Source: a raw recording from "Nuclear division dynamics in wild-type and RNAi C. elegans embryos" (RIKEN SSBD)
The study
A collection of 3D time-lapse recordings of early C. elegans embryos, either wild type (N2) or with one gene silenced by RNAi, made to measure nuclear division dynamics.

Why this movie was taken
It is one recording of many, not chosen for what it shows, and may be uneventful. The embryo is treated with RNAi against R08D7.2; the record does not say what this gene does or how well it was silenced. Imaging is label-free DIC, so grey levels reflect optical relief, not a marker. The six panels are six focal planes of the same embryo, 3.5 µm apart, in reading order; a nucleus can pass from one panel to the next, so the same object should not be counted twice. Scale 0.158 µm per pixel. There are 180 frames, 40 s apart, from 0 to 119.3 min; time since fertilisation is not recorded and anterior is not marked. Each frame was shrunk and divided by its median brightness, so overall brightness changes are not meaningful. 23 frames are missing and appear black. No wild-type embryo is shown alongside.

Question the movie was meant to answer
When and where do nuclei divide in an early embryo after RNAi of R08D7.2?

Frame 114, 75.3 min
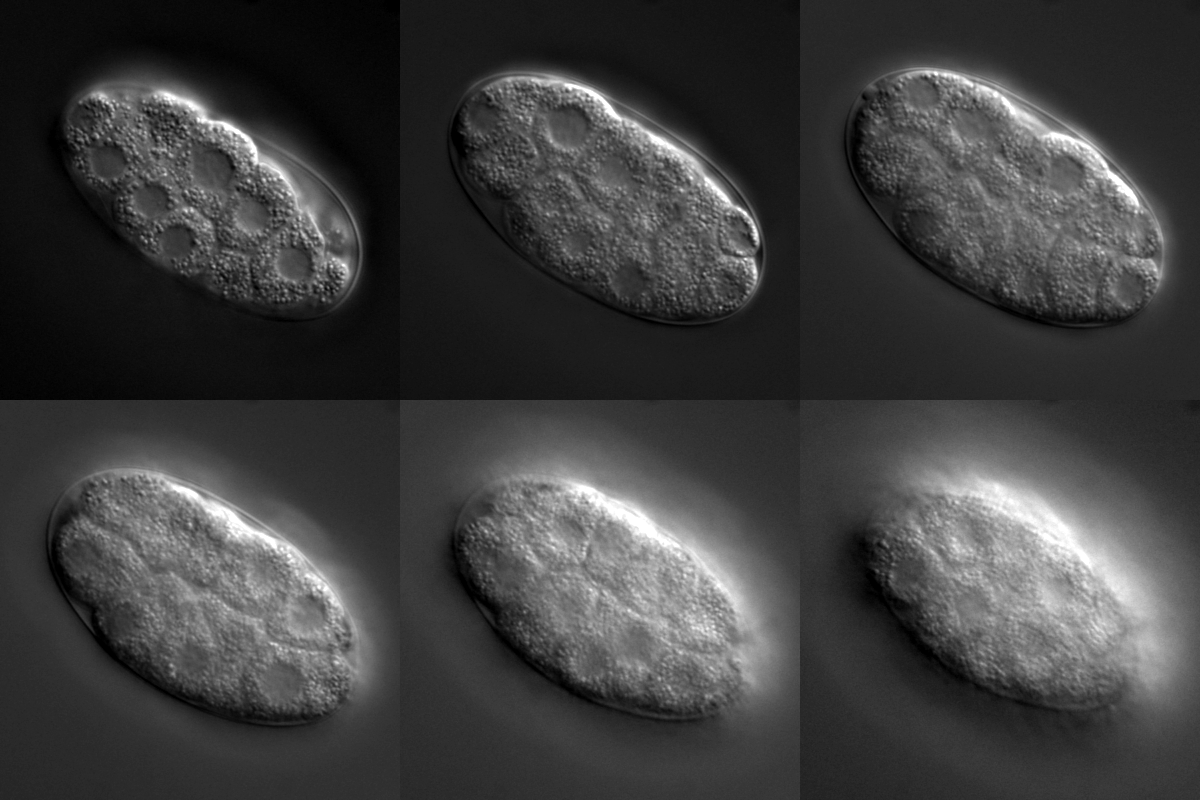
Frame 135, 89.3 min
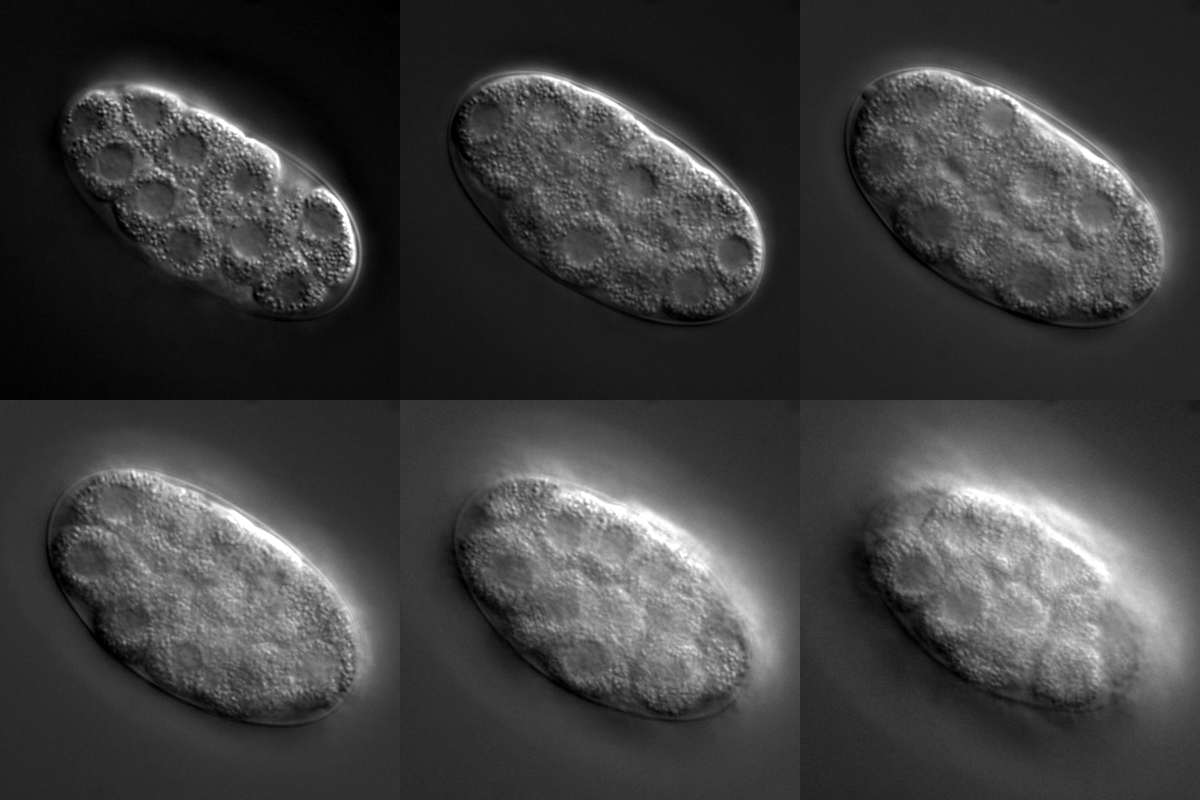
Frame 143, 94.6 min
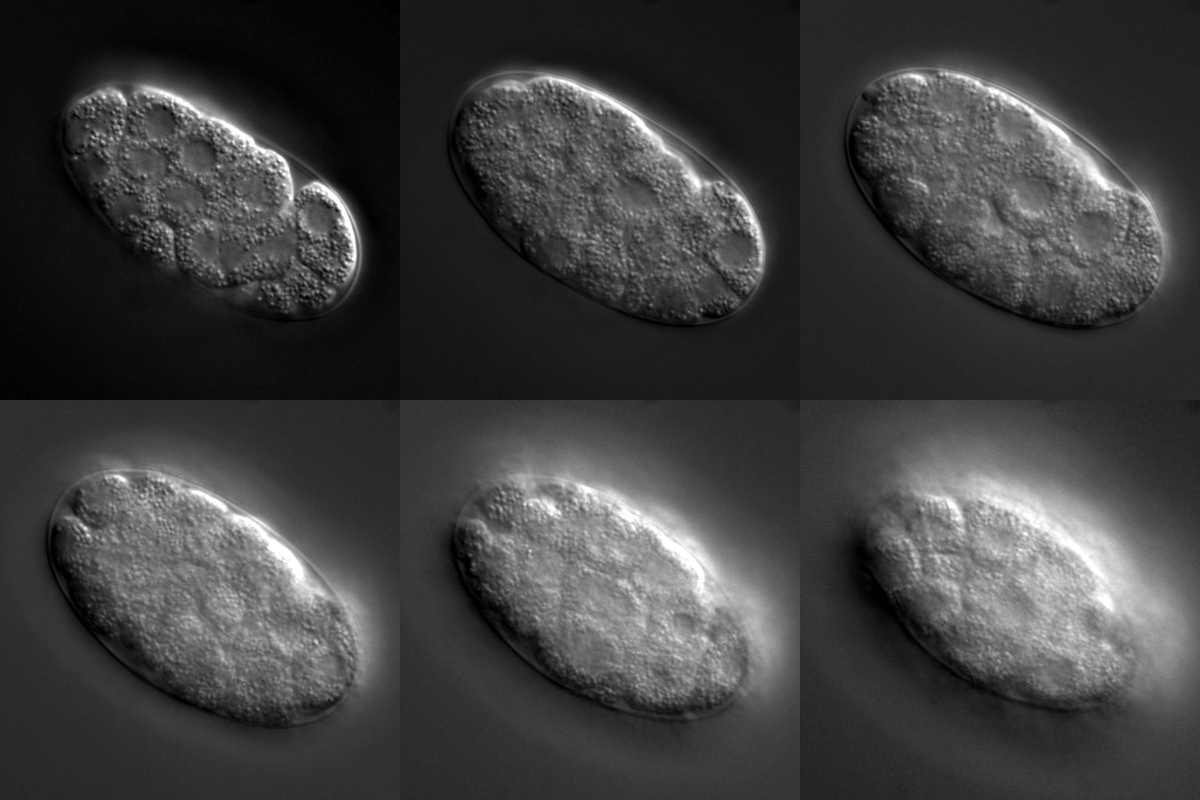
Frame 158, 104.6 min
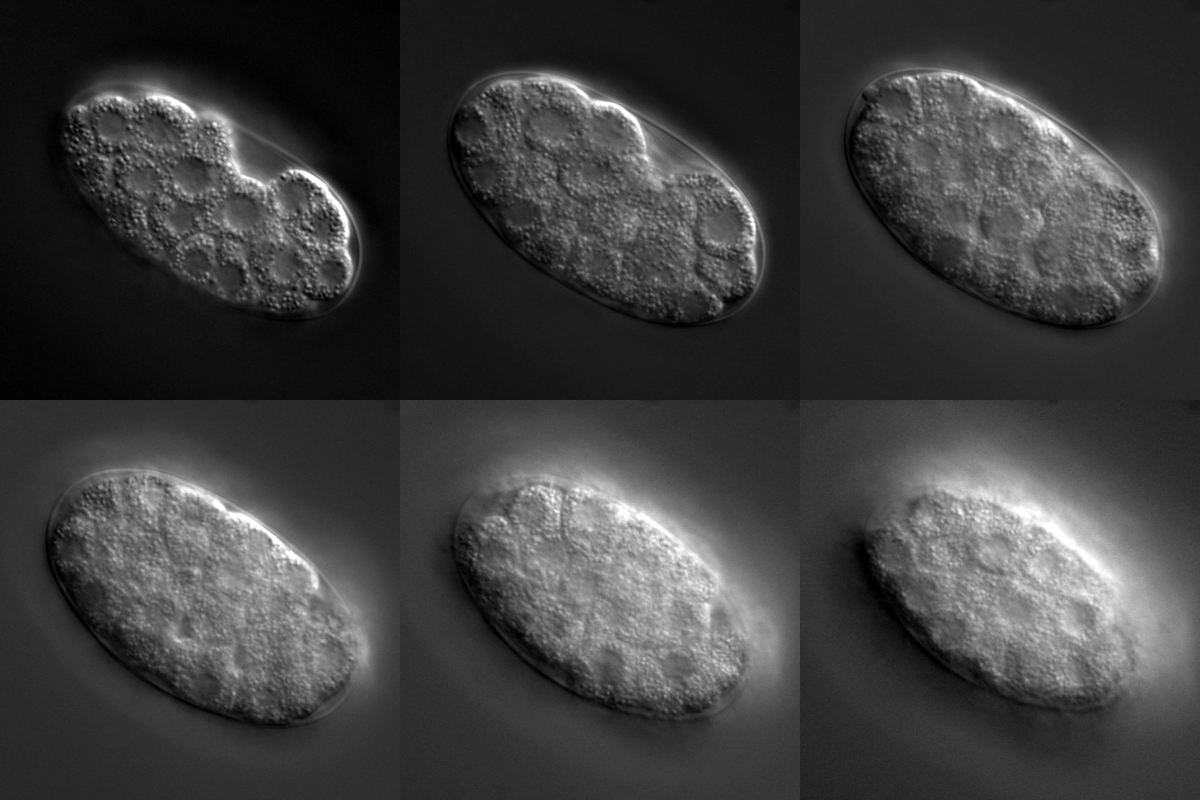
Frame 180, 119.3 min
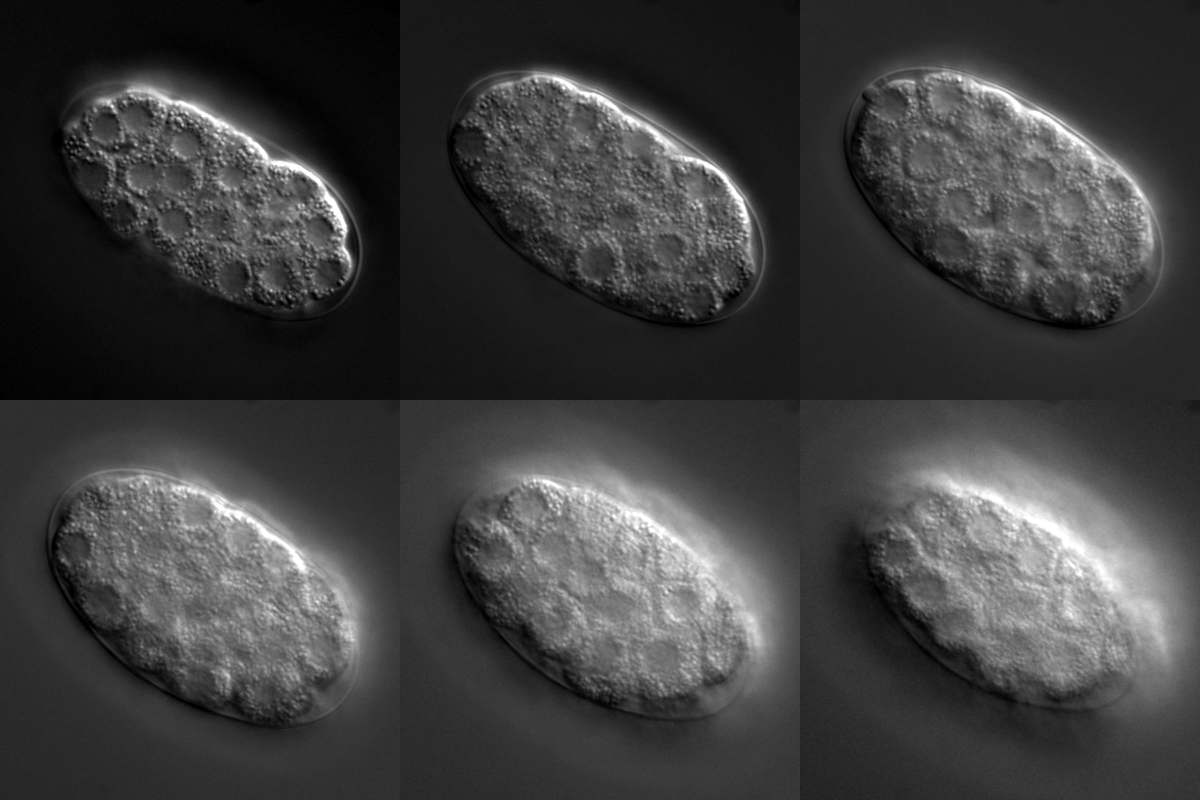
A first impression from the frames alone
The ventral surface opens in two steps, and the wide hollow persists while the presumed E daughters divide. Seen: a narrow cleft already separates the posterior cell from the cells in front by 88 min. It deepens through 95 min, becomes a broad hollow by 102-105 min, and is nearly flat by 119 min. The hollow appears in several planes, so it is not a groove in one section. The presumed Ea and Ep nuclei had sunk only about 3-4 µm and were lost at about 101-105 min, while the hollow was still wide open. Established: in wild type Ea and Ep normally ingress before they divide, and neighbours cover the gap. Inference: covering may be late or interrupted by the AB mitosis at 90-94 min, or the E cells may have divided before full enclosure. A delayed gastrulation step is the most plausible place in this movie for a mild RNAi effect, but natural variation or mounting could also give a transient hollow.

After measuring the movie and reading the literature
Belly-side hollow during gastrulation also seen in wild type
A dent that opens on the presumed belly side of this gene-silenced embryo is real, but all three untreated embryos in which it could be scored also had a dent still open when the presumed gut precursor nuclei disappeared for division, so it is not evidence for an effect of the gene knock-down.

When a worm embryo gastrulates, the two gut precursors Ea and Ep leave the ventral surface and neighbours close over them. The first reader saw a hollow on the presumed ventral flank, still wide when the presumed Ea and Ep divided, and suggested late covering as a mild RNAi effect.

What could not be tested comes first. Whether Ea or Ep is exposed at division cannot be read from label-free planes 3.5 µm apart, and cell names here rest on position and nuclear size. I claim nothing about exposure, cause or closing mechanism.

The hollow is real. A narrow gap in plane 1 appears by 83-87 min, is 6.2 µm deep and 6.1 µm wide at 94.7 min, and 6.4 by 12.3 µm at 105.3 min. It is plain in plane 2, shallow in plane 3, where a lobe reaches the posterior cell by 102 min, and absent in plane 4. The last clear E-type nucleus vanishes at 103.3-104.7 min, with the hollow near its widest, as the reader said. The panels are single sections, without projection, and the hollow spans neighbouring planes and frames.

It does not set this embryo apart. A hollow was open as the E-type nuclei vanished in 3 of 3 scorable wild types and in the RNAi replicate; a fourth wild type could not be scored. Two wild types measured 8.8 by 12.5 and 6.8 by 9.0 µm, the replicate 9.6 by 12.1.

Several results went against a perfect match. AB division to E loss took 83-84 min here and 72-77 min in the other three timed. The narrow gap began about 17-21 min before E loss here, against 2-7 min for a clear dent in 030124_02 and the replicate. Main is wider than 030124_02. In 030204_03 the automatic depth in plane 4 was about 2 µm where I read 8.8 by hand, although plane 5 gave 8.3. In main, the automatic contours failed altogether. So matching size and persistence is supported; matching onset is not shown. The replicate's timing equals wild type and temperature is unrecorded, so variation between embryos is the simpler reading (inference).

The nearest known work is PMC3583717, which shows neighbours and P4 entering this cleft in normal embryos. PMC10081768 defines the defect as uncovered Ea or Ep surface at division, 0 of 20 in controls; a dent in profile is not that. What is left is a set of sizes and timings in five embryos, not a new finding.

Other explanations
1. Mild RNAi slowing or delay of covering (about 6%). For: longest AB-to-E interval and earliest narrow gap relative to E loss (points a, b). Against: replicate's interval is 75-77 min, like wild type; hollow open at E loss in 3 of 3 scorable wild types. Temperature unrecorded; 2 RNAi embryos cannot settle it. 2. True gastrulation defect, part of Ea or Ep exposed at division (about 4%, this embryo only). For: the plane-2 floor lies over the E nuclei. Against: another nucleus lies under the plane-1 floor, a lobe bridges plane 3 by 102 min, plane 4 is closed. Not excluded. 3. View angle decides how large the profile looks (likely a contributor): planes 1-2 in main and 030124_02, planes 4-6 in 030204_03 and 040812_01, not scorable in 030212_01. 4. Imaging or processing artefact (<1%): panels are single optical sections with no projection or averaging; the hollow appears in adjacent planes and consecutive frames. Median scaling and missing black frames cannot create it; shrinking only blurs edges. Out-of-focus halo does limit depth readings in planes 3-6.

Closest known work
Nearest: PMC3583717 (opened): wild-type Ea/Ep internalisation; MS, AB, Da and P4 cells extend over Ea/Ep, P4 blebs into the gastrulation cleft, rosette sealing in 13/13. Same: a cleft next to P4 that neighbours close. Differs: fluorescent markers, and in the passages read no DIC depth of the hollow against E division. PMC10081768 (opened): DIC gastrulation-defect score, Ea or Ep not fully covered at division; 0/20 controls, 25% after afd-1 RNAi. Same question; differs by 1 µm sections and outlined exposed surface. R08D7.2 not seen in the passages read. PMC10016700 (opened): a later event, ventral cleft closure at 230-290 min after fertilisation. PMC4152275 (opened): Ea/Ep cycle 40-42 min and ingression at the 26-cell stage. Left as new: only the sizes and timings of the hollow in five embryos; no new biology.

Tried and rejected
Texture segmentation with convex-hull deficit: in main it followed the eggshell even where the hollow is plain, so its near-zero values are a failed measurement, not absence. It caught the hollow in 030204_03 z5 and 030124_02 z2 but jumps between frames. Replaced by unblinded hand readings by one observer. Hollow-peak frames were picked from views 3-5 frames apart, so peak times are good to about ±2-3 min and the lag differences between movies are not interpreted. 030212_01 not scorable. No full lineage.

